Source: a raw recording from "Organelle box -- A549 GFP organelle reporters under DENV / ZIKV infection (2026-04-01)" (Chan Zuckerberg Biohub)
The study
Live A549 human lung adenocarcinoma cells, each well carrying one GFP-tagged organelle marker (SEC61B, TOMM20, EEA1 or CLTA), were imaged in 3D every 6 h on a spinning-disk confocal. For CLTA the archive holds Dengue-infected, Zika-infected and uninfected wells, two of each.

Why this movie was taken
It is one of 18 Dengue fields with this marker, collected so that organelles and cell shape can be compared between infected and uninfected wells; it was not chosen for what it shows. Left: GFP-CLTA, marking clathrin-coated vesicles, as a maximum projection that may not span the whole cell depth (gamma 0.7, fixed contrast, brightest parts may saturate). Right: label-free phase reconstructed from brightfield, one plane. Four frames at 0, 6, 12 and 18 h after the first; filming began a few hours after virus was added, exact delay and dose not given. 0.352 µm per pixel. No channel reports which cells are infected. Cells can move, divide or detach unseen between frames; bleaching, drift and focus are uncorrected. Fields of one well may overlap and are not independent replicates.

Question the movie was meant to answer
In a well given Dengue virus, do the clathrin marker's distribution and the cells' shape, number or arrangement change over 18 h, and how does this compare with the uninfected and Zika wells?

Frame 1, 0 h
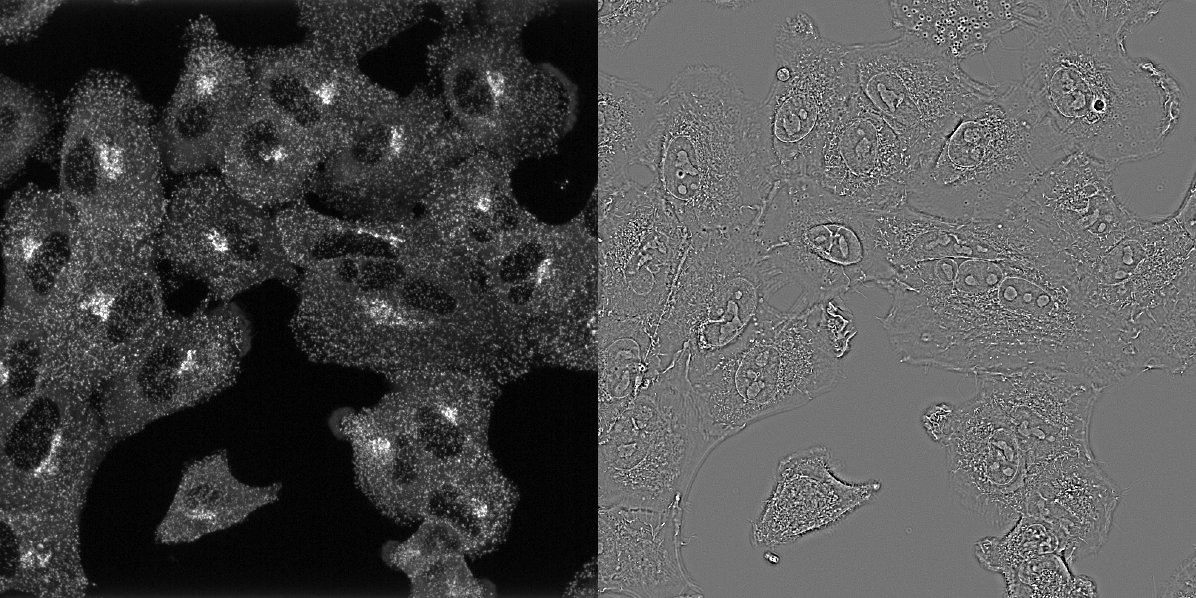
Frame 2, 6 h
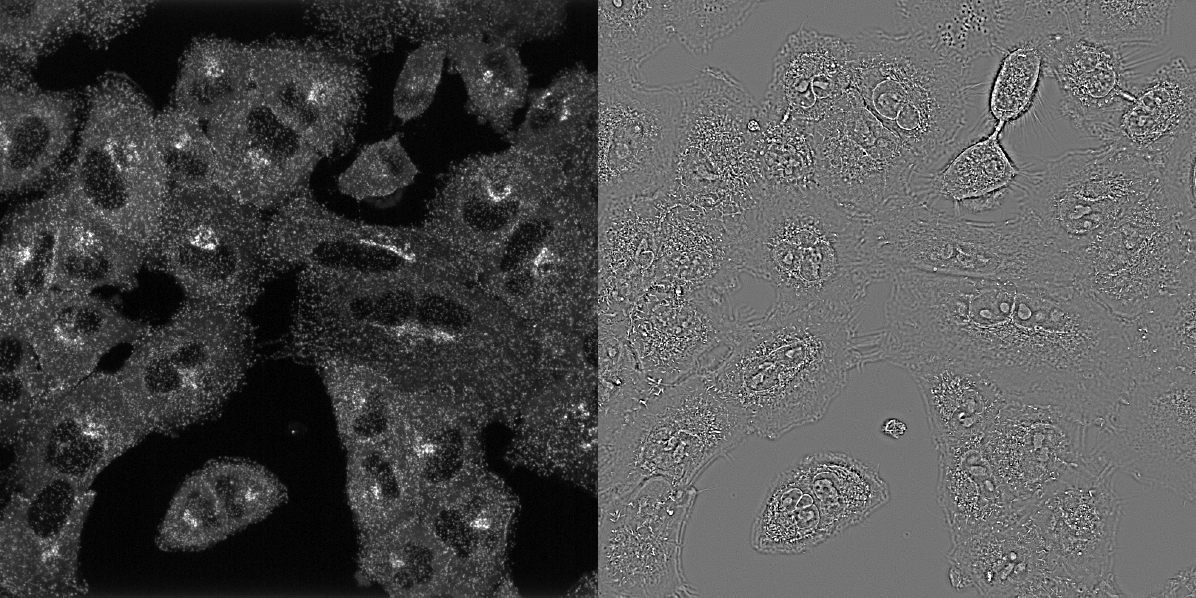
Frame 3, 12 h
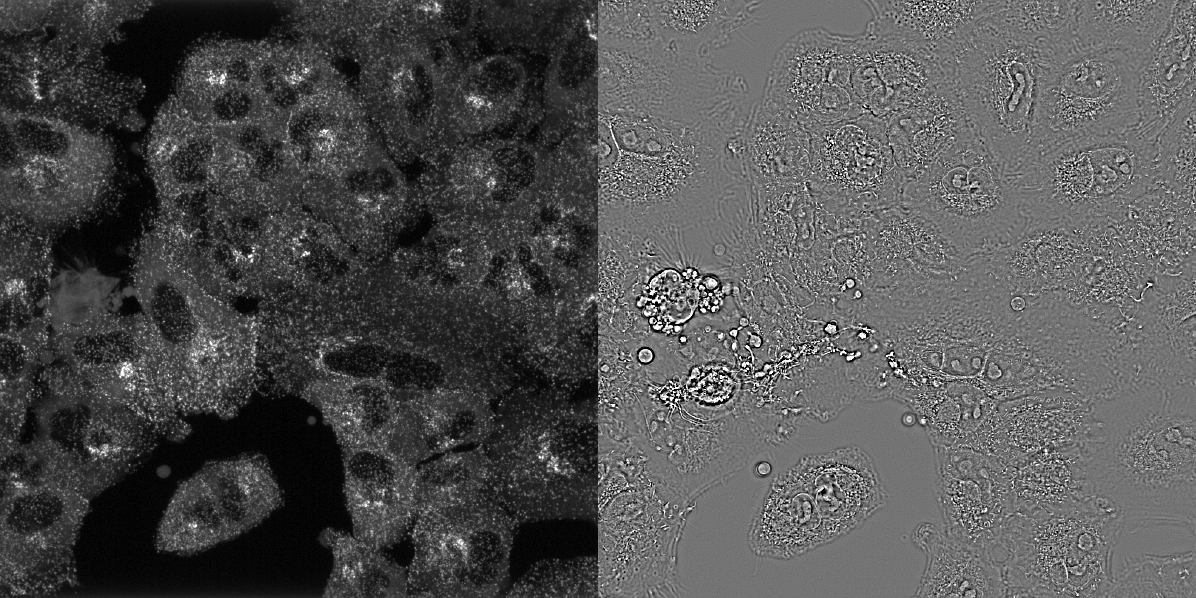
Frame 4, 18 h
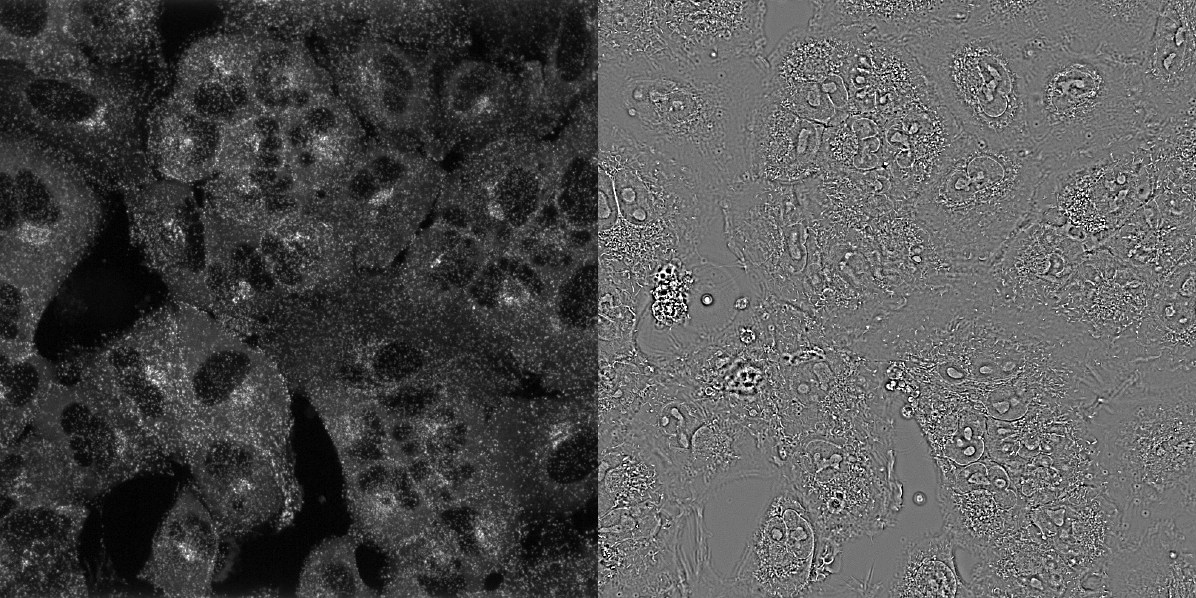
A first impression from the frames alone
Juxtanuclear clathrin clusters loosen while peripheral puncta largely persist. The frames show compact bright clusters beside most nuclei at 0 h and dimmer, granular or scattered clusters at 18 h, with puncta still dense. Earlier notes record a 36-40% loss in the brightest clusters against about 14% in puncta, and a smaller cluster loss in uninfected fields (12-24%). Uniform bleaching should not spare puncta this way. Inference: coats may be moving off the trans-Golgi/recycling compartment, or that compartment may be fragmenting as virus-driven membrane remodelling proceeds. Crowding, recent division, flattening or a shift in imaged depth could also do this. Only one dengue well was measured.

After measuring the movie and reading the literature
Clathrin hub beside nucleus dims in dengue wells
In 3 of 3 dengue fields (2 wells) and 0 of 2 uninfected fields (2 wells), the brightest clathrin patches beside the nucleus faded over 18 hours clearly more than the small clathrin dots elsewhere, but which cells were infected and why the patches faded are untested.

The decisive tests could not be run: no channel marks infected cells or the Golgi, full stacks were unavailable, and cells were not tracked. What follows concerns fields, not infected cells.

Clathrin coats are seen here as scattered dots and as a bright patch beside each nucleus, presumed to be trans-Golgi and recycling membrane. The first reader proposed that in dengue the patch loosens and fades while dots persist. Fading of the brightest patches is real; loosening is not established.

In the main field the excess brightness of the fifteen strongest patches falls by 54% over 18 h, while dots lose about 20%. Patch divided by dots falls to 0.60, 0.60 and 0.70 in 3 of 3 dengue fields (two wells). It stays at 0.93 and 0.96 in 2 of 2 uninfected fields (two wells). The order held in 18 of 18 measurement settings. Starting values are alike. With two wells per arm, no well-level test can be significant.

Other measurements oppose this. Relative integrated excess falls at least as much in uninfected fields. The median over all detected peaks, many of them not hubs, falls more in uninfected fields. Thresholded mass and area overlap between arms. I moved to the brightest fifteen after seeing that detection was loose, so the claim is limited to the brightest patches.

Uniform dimming, simulated in two fields, gives about 0.87, enough for the uninfected change but not for dengue; blur moves the ratio the other way. Sharpness is constant. Crowding is unlikely alone, since uninfected D1 keeps brighter patches at similar occupancy, though it too drops in the last interval. The maximum projection could have produced the effect if hubs moved out of the projected depth or cells changed thickness; nuclei look more lobed in dengue fields, by eye only. Averaging is a lesser risk, because fields and apertures were checked separately. Excerpting matters: 3 of 18 dengue fields were seen.

The effect may not be dengue-specific. The one Zika field opened gives 0.74; another, whose label I inferred, gives 0.93.

Virus-associated loss from the hub is the best explanation, at about even odds. Cause and mechanism are untested. The record has no analysis. The nearest opened paper shows dengue and Zika dispersing or expanding a cis-Golgi marker at 48 h; dengue also lowers TGN46 in A549 nuclear fractions at 28 h. What remains new is the clathrin readout in live cells, so this is a new case of a known kind.

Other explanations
1. Bleaching or falling reporter level only (0.05). Could explain the uninfected change. Against: 30% uniform dimming gives normalised 0.86-0.87, not 0.60-0.70 (simulated in 2 fields).
2. Crowding or division giving smaller, fainter clusters (0.15). Against: D1 at matched occupancy, one field only. For: D1 itself falls in the last 6 h, and cell number was not measured because automatic nuclear segmentation was unusable.
3. Changed thickness or depth of the hub relative to the maximum projection (0.15). Nuclei in dengue fields look more lobed and crowded at 12-18 h (by eye, not counted). Flat sharpness argues against gross defocus only.
4. Well or field chance, or choice of measure (0.15). Two wells per arm; three field-level measures disagree.
5. Scattering with conserved signal: disfavoured, not excluded. Excess also falls in an 18 px aperture (0.55-0.70 in dengue at 15 clusters) and spread does not rise; dispersal beyond about 6 µm would be missed.

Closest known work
NEAREST: PMC8648732 (opened in passages). Dengue and Zika make GM130-marked Golgi expand or disperse at 48 h in Vero, BHK-21 and mosquito cells; NS1 alone does so. Same: flavivirus disturbs the juxtanuclear Golgi. Differs: cis-Golgi marker, fixed cells, later, no clathrin, not A549. Left as new: fading of juxtanuclear clathrin light chain relative to peripheral dots in live A549, within 18 h of filming.
PMC3966871 (opened in passages): DENV-2 in A549, 28 h; TGOLN2 0.38 of mock in the nuclear-fraction table. Same cell line and presumed compartment. Differs: fraction proteomics, no imaging.
PMC8699624 (opened in passages): Zika viroplasm beside a bean-shaped nucleus, Golgi at its core and around it; dengue viroplasms mature at 48 h. Differs: no clathrin readout in the passages seen, mainly Zika.
PMC8435300 (abstract opening only): Golgi barely visible by EM in Zika-infected glioblastoma cells.
PMC9133654 (abstract opening only): CLINT1 mediates dengue infection; no localisation result seen.

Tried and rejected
- Unrestricted detection picked up margins and cytoplasm, so it was replaced by the brightest 15 per field; its result ran against the claim and is reported. The switch was made after seeing it.
- Relative integrated excess also ran against the claim; its background is distorted by cell edges, probably inflating sparse starting fields (inference).
- Automatic nuclear count and shape unusable.
- Two robustness scripts returned nothing; a shorter one ran.
- A view of 'other7' was refused, so its label and appearance are unchecked.
- Same-cell tracking not attempted at 6 h spacing.
- Other listed movies not opened (limit of 5).

